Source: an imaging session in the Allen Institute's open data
# A motor cortex neuron that went quiet a minute after its activity began to earn water

For 21 minutes, one neuron in a mouse's motor cortex controlled the animal's water supply. Each time the cell fired strongly during a trial, a spout moved towards the mouth. On average, such cells become more active within minutes. This one did the opposite. After a busy first minute it fell to about a quarter of its earlier active time, and it never recovered. Had it simply carried on as before the task, it would have earned about twice as many rewards.

The surrounding circuit was far from indifferent. Some cells answered the start of a trial as strongly at the end as at the beginning. Others were switched off during drinking, one of them for so long that it was still quiet in the next trial. The session shows a piece of cortex that registers both the cue and the outcome, while the one cell that matters is at best weakly timed to the task.

## The circuit and the experiment

Layer 2/3 of primary motor cortex is a network of interconnected excitatory and inhibitory neurons. It combines input from sensory cortex, frontal cortex and thalamus, and drives the deeper cells that send commands to the brainstem and spinal cord. A brain–computer interface asks whether the brain can find and recruit one arbitrary member of this network, guided only by the consequences of its firing.

The mouse was a head-fixed, four-month-old female whose excitatory neurons made the calcium indicator GCaMP6s. Twenty-one cells chosen by the experimenter were followed 125 µm below the surface, in the upper part of layer 2/3, at 19 images per second. They were recorded for 3.6 minutes without trials and then throughout the task. How much training the mouse had already had is not recorded.

Each trial began with the spout resetting out of reach and a tone. Whenever the fluorescence of the "conditioned neuron" exceeded a threshold, the spout stepped forward, faster for brighter signals. Steps followed the fluorescence by about 0.07 s throughout the session. Nine steps, about 6 mm, within 10 s let the mouse lick for water. After a pause of several seconds, the next trial could start only once the neuron had been quiet for half a second.

Activity is given as ΔF/F, the rise above a cell's baseline fluorescence. A value of 1 is a doubling, and a cell above that level is called active. Shading around curves is the standard error across trials.

A study of this task across ten mice found that the conditioned neuron's response roughly doubled within 40 trials, while most neighbours changed little (Daie and colleagues, 2026, preprint, PMC12991118). The measurements below come from one session in one mouse. The mechanisms offered for them are interpretations.

## The conditioned neuron lost most of its activity after one minute

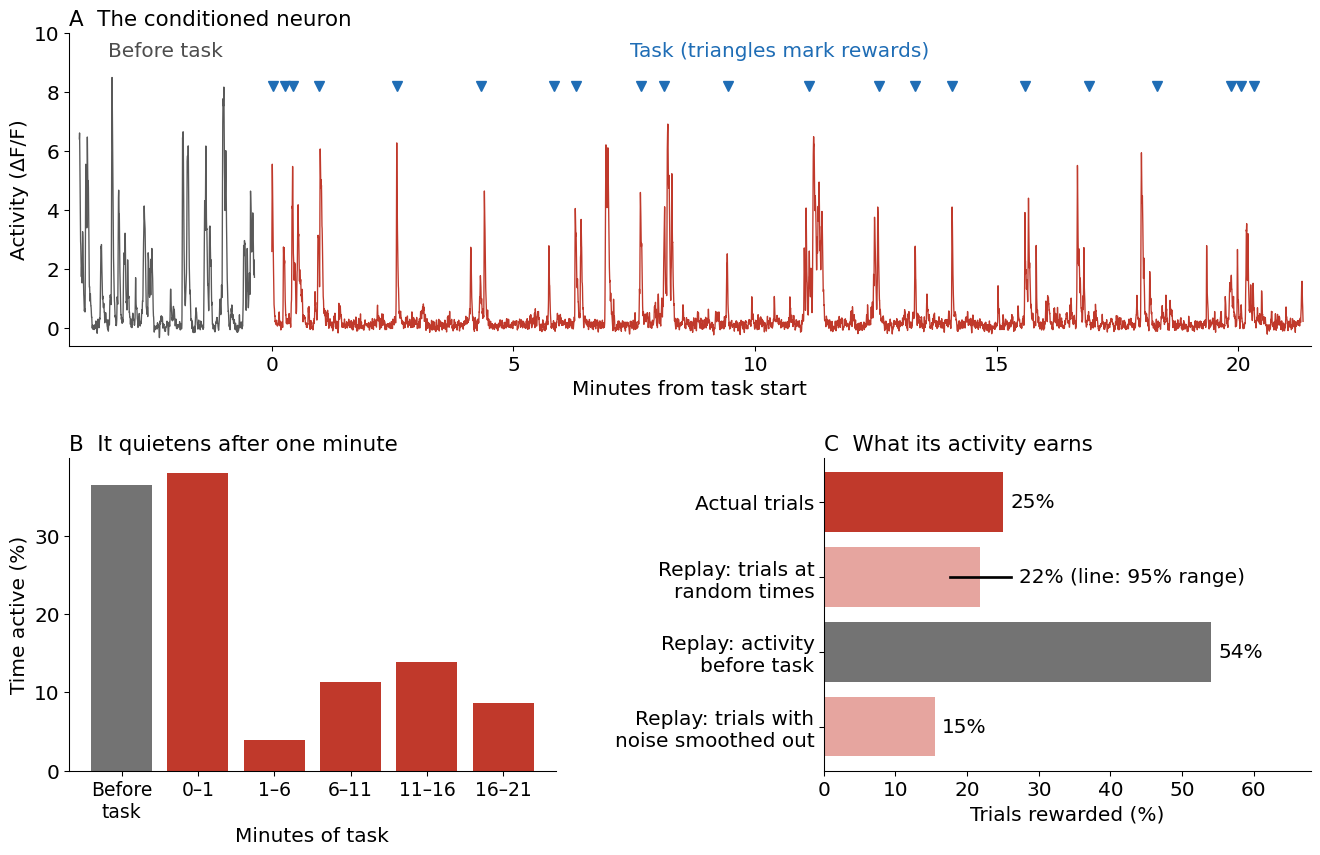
Before the task, the conditioned neuron was active 36% of the time. It kept this up for the first 65 s of the task (38%) and won four of the first five trials. Over the remaining 20 minutes it was active only 9.5% of the time. No stretch of the task as long as the earlier recording exceeded 17%. Its bursts became rarer, from 3.6 to 2.2 per minute, and their median length fell from 6.8 to 2.8 s.

The mouse was rewarded on 21 of 84 completed trials, with 6, 5, 5 and 5 rewards in successive quarters. The threshold was lowered four times, by 29% in all, but this mostly offset a 22% dimming of the cell's baseline. With dimming and threshold changes both removed, there was still no improvement.

The cost of the quietening can be estimated by replaying the cell's activity through a model of the spout, which reproduces 83 of the 84 real outcomes. Activity from before the task, dimmed to match and run under the same rules, would have won 54% of trials. The real figure was 25%.

The cell had not slipped out of view, because its largest bursts reached 6 to 7 ΔF/F in every quarter of the task. Nor had it just been picked during a lucky spell: it had been chosen by about a minute into the earlier recording, and was active for 33% of the remainder. The mouse still wanted water. It collected all 21 rewards, a median of 0.24 s after the spout arrived.

Other cells also quietened, though most by less. The median cell kept 76% of its earlier mean activity and the conditioned neuron kept 36%, the second largest fall. At about the same time the brain settled into a position some 1.5 µm from where it had been, although the cell stayed quiet when the brain later shifted back. One guess is that the mouse relaxed, removing a movement-related or arousal-related input on which this cell depended.

## Its bursts were barely timed to the trial, and noise blurred the feedback

A neuron could earn more without firing more, by saving its bursts for the 10 s when they count. This one did so weakly, if at all. Trials placed at random times under the same rules would have won about 22%, or as few as 16% with other ways of shuffling, against the real 25%. Of 27 large bursts that rose out of quiet, 22 began during a trial, where chance predicts 18 (p = 0.15). Nor did the winning bursts grow: their median peak was 3.1 ΔF/F for the first seven rewards and 2.7 for the last seven.

The spout was an unreliable guide to what the cell was doing. The threshold lay close enough to baseline for image-to-image noise to cross it, and 42% of forward steps came while the neuron was within 0.5 ΔF/F of baseline. In 51 failed trials the neuron never became active, yet the spout typically advanced three of the nine steps. With the fast noise smoothed away, the same activity would have earned about 13 rewards instead of 21.

Bursts still mattered: 17 of the 21 spout arrivals came within 2 s of the cell being active. In the other four, a burst earlier in the trial had brought the spout part of the way. But reinforcement can only strengthen activity that occurs and has recognisable consequences. Here there was about one reward per minute, and much of the spout's movement meant nothing. That may be why performance never improved, although one session cannot establish the cause.

## The cue reached the circuit and did not wear off

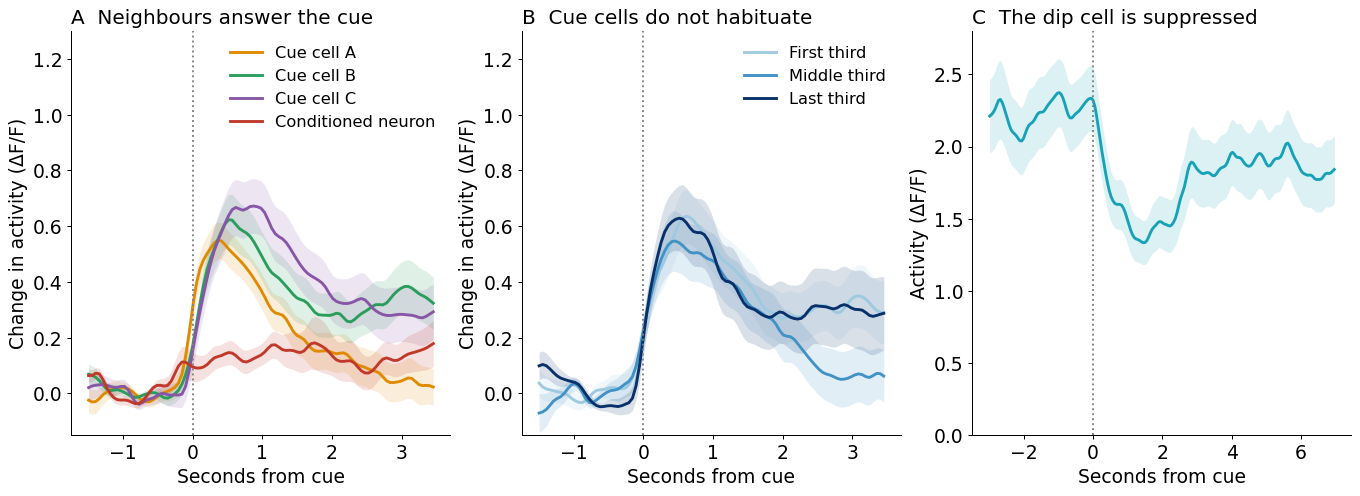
About ten of the 21 cells increased their activity at the start of a trial, and one decreased it, beyond what randomly shifted trial times produced. Most of the increases were small enough to be light from surrounding axons and dendrites. Three stood out, at 0.5 to 0.6 ΔF/F over the first second. These cue cells, A, B and C, peaked about 0.4, 0.6 and 1.0 s after the tone. The conditioned neuron rose by only 0.13, close to the 0.10 that results simply from starting trials when it is quiet. That weak start is expected, since conditioned neurons in this task are chosen for weak cue responses, but it did not reliably grow.

The cue cells showed no habituation. Their mean response was 0.54, 0.50 and 0.56 ΔF/F in successive thirds of the session, although three trials in four ended with nothing. No cell's cue response showed a reliable trend across trials.

The suppressed cell, here called the dip cell, was one of the two most continuously active. On trials that followed a failure, when it was not already quiet from drinking, its signal fell by 39% within 1 to 2 s of the cue.

The earliest response began at or just before the tone, which followed the command to reset the spout by 0.18 s. The trigger therefore probably includes the sound or feel of the apparatus, or a quick movement in response. Whatever its source, a dependable start signal was present in this patch of cortex, and there was no sign that it was being passed on to the conditioned neuron. The ten-mouse study suggests that learning draws on a different signal, rerouting preparatory activity from cells that fire before the trial begins.

## Seven cells fired together, and the conditioned neuron joined them for a while

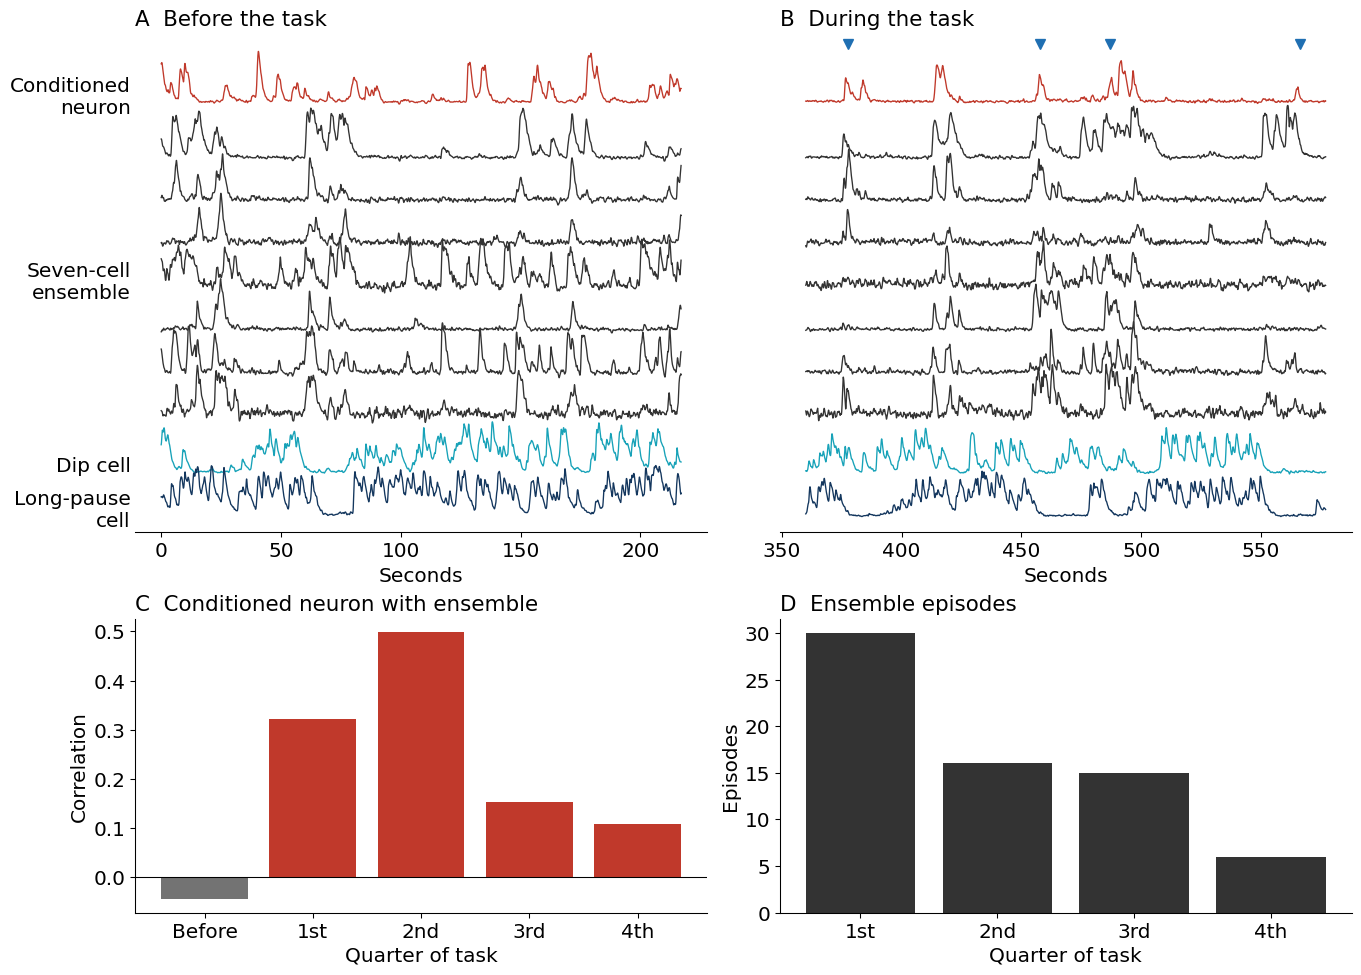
The strongest pattern in the circuit was present before any trials. Seven cells rose and fell together in episodes lasting seconds. Their mean pairwise correlation was 0.44 during the task and 0.54 before it, against 0.03 among the other fourteen cells during the task. They were not duplicate views of one neuron, since their fast noise was independent and they also had separate bursts. Across all pairs of cells, the pattern of correlations before the task predicted the pattern during it (r = 0.73).

The two most continuously active cells tended to stop when this ensemble started. The dip cell's correlation with the ensemble was −0.50 before the task and −0.24 during it. The other, called the long-pause cell for reasons given below, showed a weaker opposition of about −0.2 in both periods.

The conditioned neuron appeared to change its relationship to the group. In the short recording before the task it was unrelated to the ensemble (r = −0.04). During the task the two were correlated (r = 0.32, p < 0.001); the example in the figure comes from the period when this was strongest. The conditioned neuron began a burst around 52% of ensemble episodes, against 21% expected by chance.

The closed loop could produce such a link trivially, with the neuron moving the spout and the ensemble reacting. However, the correlation was still 0.27 in the pauses between trials, away from rewards, when the neuron had no control of the spout. It was also unchanged after allowing for measured brain motion.

The link did not last. It was 0.32 and 0.50 in the first two quarters, then 0.15 and 0.11. Ensemble episodes also thinned, with 30, 16, 15 and 6 in successive quarters. About half of the first 30 came in the opening 80 s, so the ensemble calmed at about the same time as the conditioned neuron. The later decline, and the fading link, may be partly optical. The image drifted about 5 µm, and the baselines of these seven cells dimmed by 25%, against 7% for the rest.

The ensemble may reflect shared input during bouts of body movement. It was slightly more active when the brain jostled (r = 0.16), and the dip cell was less active then (r = −0.28). On this reading, the conditioned neuron fired in the task partly when the mouse stirred. No direct record of body movement was available to confirm it.

## Drinking silenced some cells and recruited others

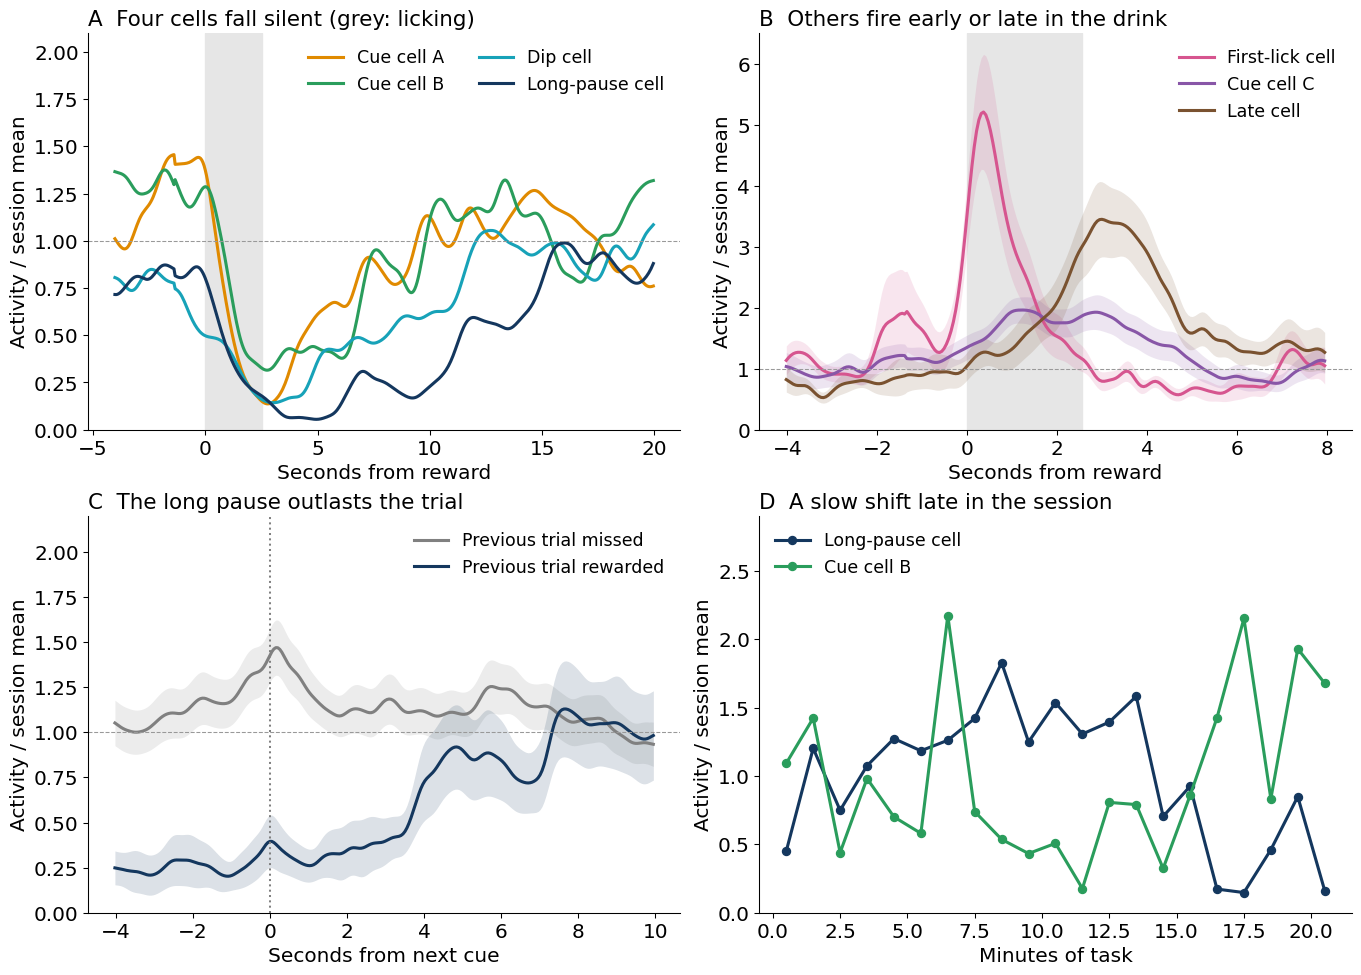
Each reward brought a bout of licking that lasted about 2.5 s. Four normally busy cells shut down. Between 2 and 4 s after the reward, the long-pause cell was at 13% of its session mean, the dip cell at 16%, cue cell A at 19% and cue cell B at 37%. The first three were below their mean after all 21 rewards, and the fourth after 20. Because the indicator fades slowly, falls this steep suggest that firing nearly stopped as drinking began. Suppression can only be seen in cells that are already active, so quieter cells may have been inhibited too.

Other cells were recruited at different moments. A first-lick cell peaked 0.4 s after the reward, at about five times its mean. Cue cell C stayed at nearly twice its mean through the bout. The three cells that responded alike to the cue thus split at the reward, with two silenced and one excited.

A late cell climbed slowly to about three times its mean at 3 s, just as licking ended. This response grew, from 1.5 times its mean after the first ten rewards to 4.5 times after the last eleven. Lick bouts meanwhile lengthened from 2.1 to 3.1 s, so the cell may follow prolonged licking.

Brain motion did not account for the reward responses, and a general dimming or brightening could not move cells in both directions. The suppression did not need an immediately preceding burst in the conditioned neuron, as it also followed the four rewards that lacked one. Eleven unrewarded bursts left cue cell A unaffected, at 110% of its mean. Failed trials ended without a reliable response from any cell.

Water itself may not be the only cause. In eight bouts of licking at a dry spout, the first-lick cell still rose about threefold, and the dip cell and cue cells A and B fell to about 40–60% of their means. The long-pause cell was already that low beforehand and fell no further. Part of the reward response is therefore probably about the act of licking.

Opposite responses to movement are known from deeper motor cortex. Recordings from layer 5 found that some cells slow because their voltage fluctuations shrink, while others speed up through a mechanism that depends on noradrenaline (Cell Reports, 2015, PMC4451462). A similar withdrawal of input could silence these superficial cells, as could local inhibition. Calcium signals cannot distinguish the two.

## One cell carried the last outcome into the next trial

The four suppressed cells recovered at very different speeds. Cue cell A regained half its mean activity 4.4 s after the reward, and the dip cell and cue cell B did so at 7 to 8 s. The long-pause cell took 11 s to get that far and 15 s to reach three quarters.

The next cue came a median of 7.6 s after a reward, so the pause ran into the following trial. Over the first 3 s of that trial the cell averaged 0.6 ΔF/F if the previous trial had been rewarded and 2.2 if it had failed. In 78% of comparisons between one trial of each kind, its activity was lower after the reward. No shifted version of the outcome sequence gave so clear a separation. The other three suppressed cells did not reliably distinguish the previous outcome at that point.

A downstream neuron could therefore read recent success from this cell's silence. It need not be a dedicated memory. The cell also paused before the task, and it fell to 39% of its mean after unrewarded bursts of the conditioned neuron, not reliably different from the fall after rewards. It may instead track a calm state that is quickly interrupted and slowly restored. There was no sign that the mouse benefited from a recent success: 19% of trials after a reward were won, against 26% after a failure.

## Cells kept different time over the session

At about 16 minutes, the long-pause cell changed its habits. It had spent 60% of the time above 1.5 ΔF/F since the opening trials, and now spent 15%. Cue cell B went the other way, from 7% to 24%. Both kept their peak sizes, and their baselines changed by only about 3% and 6% across the task, which argues against a loss of focus. The change came around the last lowering of the threshold, but it happened once and the timing may be coincidence. A slow shift in arousal or posture is the simplest guess.

One other cell was remarkable for its steadiness. It produced 48 large, isolated bursts, typically 4 ΔF/F and 3 s long, with little in between. Its rate was 1.9 per minute before the task and 2.2 during it, and it had no reliable cue response. Whatever quietened the conditioned neuron did not act on every cell.

## What the session suggests

This small sample of layer 2/3 contained a stable start signal, a strong response to drinking and a trace of the last outcome lasting more than ten seconds. Those signals were not enough to bring the conditioned neuron under control. The high activity it showed when chosen lasted only a minute into the task, perhaps because it depended on the animal's state. The guess worth testing in other sessions is that a neuron is learnable only if it keeps firing once the animal has settled down to wait.

One uncertainty remains about the protocol. It scheduled about 2.5 s of blue light after each trial, starting just over 2 s after any reward. No light artefact appeared, and no cell responded reliably at that time after failed trials, but whether the light was on is not recorded. If it was, it could have contributed to the late cell's response, the long pause and the slower changes described here.

